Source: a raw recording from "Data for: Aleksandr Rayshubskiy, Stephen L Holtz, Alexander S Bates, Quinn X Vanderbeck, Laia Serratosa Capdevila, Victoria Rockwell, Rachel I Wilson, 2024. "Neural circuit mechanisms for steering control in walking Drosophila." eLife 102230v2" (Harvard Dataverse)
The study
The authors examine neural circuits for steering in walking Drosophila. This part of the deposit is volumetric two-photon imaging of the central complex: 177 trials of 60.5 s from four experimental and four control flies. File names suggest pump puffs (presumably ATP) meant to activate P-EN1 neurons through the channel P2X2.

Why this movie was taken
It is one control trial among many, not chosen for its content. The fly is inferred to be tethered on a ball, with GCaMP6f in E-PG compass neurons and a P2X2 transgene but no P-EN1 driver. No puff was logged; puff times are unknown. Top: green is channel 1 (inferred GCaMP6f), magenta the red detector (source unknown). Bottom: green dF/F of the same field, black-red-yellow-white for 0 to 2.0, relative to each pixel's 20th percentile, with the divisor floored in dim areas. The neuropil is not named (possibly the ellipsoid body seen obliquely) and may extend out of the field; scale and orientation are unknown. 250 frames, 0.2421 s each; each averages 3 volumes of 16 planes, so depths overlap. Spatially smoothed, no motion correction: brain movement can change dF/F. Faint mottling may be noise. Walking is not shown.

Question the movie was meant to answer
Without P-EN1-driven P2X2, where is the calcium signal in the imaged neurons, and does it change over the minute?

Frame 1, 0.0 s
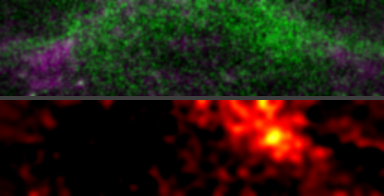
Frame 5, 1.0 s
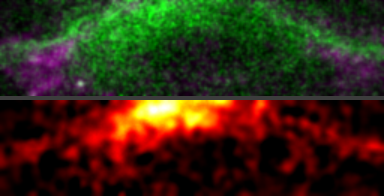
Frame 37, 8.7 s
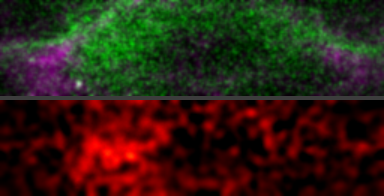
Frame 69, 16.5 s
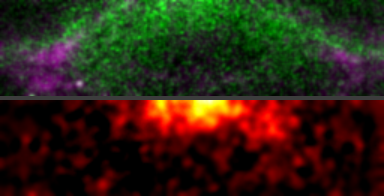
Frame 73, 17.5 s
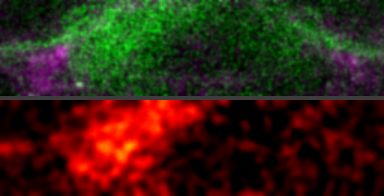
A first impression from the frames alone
The lateral strands appear tuned to heading: they follow a bump on the favoured flank or crown but stay weak for a strong bump on the opposite flank. Seen: the strand beside the favoured flank (occupied at 43.0 and 60.5 s) is strong at 3.4, 19.0, 50.8 and 56.9 s. The opposite strand is also visible with a bump on this flank or the nearby crown, at 5.1, 35.2, 48.4, 50.1 and 56.9 s. At 22.4 s the bump on the opposite flank is strong, yet neither strand is clearly raised. The two strands also differ: with the bump at or just past the crown (25.8 and 49.1 s) the strand on the non-favoured side looks at least as strong as the other. Known: neighbouring E-PG wedges project to opposite halves of the protocerebral bridge. A tract pooling all E-PGs might therefore track bump amplitude rather than location. Inference: each visible strand may carry only some headings, either a real sorting of neurites or a limit of which neurites lie within the imaged depth. The notes report the coupling, but not this near-silence for a strong opposite bump or the different preferences of the two strands.

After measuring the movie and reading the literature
Compass-neuron side cables carry only some headings
In all four recordings of one living fly, thin nerve bundles beside the ring-shaped brain compass lit up much more for some positions of the compass signal than for others, and in that fly and a second one fine strands inside a bundle preferred different positions.

E-PG neurons hold the fly's heading as a bump of calcium on the ellipsoid body, and each also sends a neurite to one of two small lateral neuropils, the galls. The thin strands leaving this arch are probably those neurites. That is inferred and cannot be tested here: no gall is in view and depths are averaged. The driver does label E-PGs that reach the gall.

The first reader said that the strands follow a bump on the favoured (left) flank and nearby crown but stay weak for a strong bump opposite. The pixels agree in four of four trials of this one fly. By bout, the left strand averages 0.66 for left-flank bumps against 0.06 for right, and the right strand 0.34 against 0.13, in 26 and 14 bouts. Bump amplitude alone predicts strand signal poorly; position predicts it well. Two results narrow the claim. Right-flank bumps are dimmer in absolute fluorescence, so the right strand's bias is only about twofold, and that strand is not silent. And the non-favoured strand exceeds the other only in some near-crown frames, not on average.

Scatter cannot explain a right strand that answers best to the far flank, and measured in-plane motion is far too small; movement in depth was not measured.

The strands also have parts. In the left strand an upper component answers left-flank bumps, while one about four pixels lower answers the left crown and, weakly, the opposite flank. The lower exceeds the upper in 9 of 12 crown bouts and never in 31 left-flank bouts; crown bouts occur in only two trials. The right strand's split is weaker, 9 of 12 against 20 of 31. In a second fly, the right strand's two components swap: 10 of 10 right-side bouts favour one, 3 of 4 bouts near the crown the other, though these are few and clustered. That strand prefers the right flank, so the favoured side does not repeat. A third fly's bump hardly moved.

The likeliest account, about 60%, is that E-PG neurites from different wedges run side by side while the imaged bundle samples some wedges more than others. Averaging over depth could by itself produce the whole-strand bias, by missing neurites, but not opposite tuning in neighbouring rows. The connectome supports sorting, since odd and even wedges reach dorsal and ventral gall, but it predicts four lobes 90 degrees apart, which I did not see; the broad bump makes that a weak test.

The source paper's text analyses the ellipsoid body only. What remains new is modest: in vivo position tuning of these strands and their parts, in two flies.

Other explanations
1. Unequal signal scaling: right-flank bumps are dimmer, so equal dF/F is not equal output. It can explain a good part of the right strand's bias, not the left strand's zero slope. A contributor.

2. Non-E-PG neurites labelled by 60D05, or E-PG calcium invading axons unequally: not excluded, about 20%.

3. Fixed one-sided sorting of headings to the two galls: about 5%; the favoured flank differs between flies and both fly02 strands favour the same flank.

4. Scattered light or blur: about 4%. The right strand responds more to the far left flank than to its own; flanking bands move mostly 0.05-0.3; tuning holds without subtraction.

5. Movement: about 4%. Registration SD 0.2-0.5 px with rare jumps to 4 px in trial 16; a fiducial spot differs 0.26 px between crown and left-flank bumps while the strand peak moves about 4 px. In-plane only: movement in depth was not measured, though red strand signal barely changes (up to 0.09).

Remainder, about 7%: other causes.

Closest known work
NEAREST: PMC9477501 (opened; passages and Fig 56 caption), connectome. E-PGs from odd and even EB wedges target dorsal or ventral gall, four tiles 90 deg apart per compartment, function "unknown". Same: separate heading subsets for gall compartments. Differs: anatomy only, and predicts four lobes that I did not see. Left as new: in vivo position tuning of the lateral strands and of parallel components within them, in 2 flies.

PMC5440168 (opened): E-PG anatomy and EB bump imaging; says gall arborisations "do not exhibit a stereotyped pattern"; images E-PG gall responses to P-EN stimulation in dissected brains. No heading tuning of gall neurites in the passages read.

PMC6283239 (opened): gall compartments and E-PG nomenclature; no activity.

PMC6386519 (opened): E-PG gall projections labelled with R60D05-LexA; development.

PMC12279373 (opened): source; EB only.

Ten searches found no heading tuning measured in the tract or gall; they cover open titles and abstracts only, and Wolff 2015 itself was not read.

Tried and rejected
- Strand follows bump amplitude only: rejected.
- Scatter, in-plane motion and red-channel confounds: rejected as main causes.
- Saturation and duplicate frames: saturated about 0.02%, no duplicates.
- Fixed preference for the left flank: contradicted by fly19.
- Clear 90-degree periodic tuning: not seen; weak test, because the bump is broad and the ring is cropped.
- Fly01: uninformative.
- PROJECTION AND AVERAGING: each frame averages 3 volumes of 16 planes, so strands at different depths are superimposed. That could create or hide whole-strand bias (neurites outside the stack are missing) and could place unrelated neurites side by side. It cannot by itself make one row follow the left flank and its neighbour the crown. Smoothing mixes the rows and would weaken, not create, their difference. The dF/F floor was avoided by using raw green for the strand measures.
- First script failed on an import.

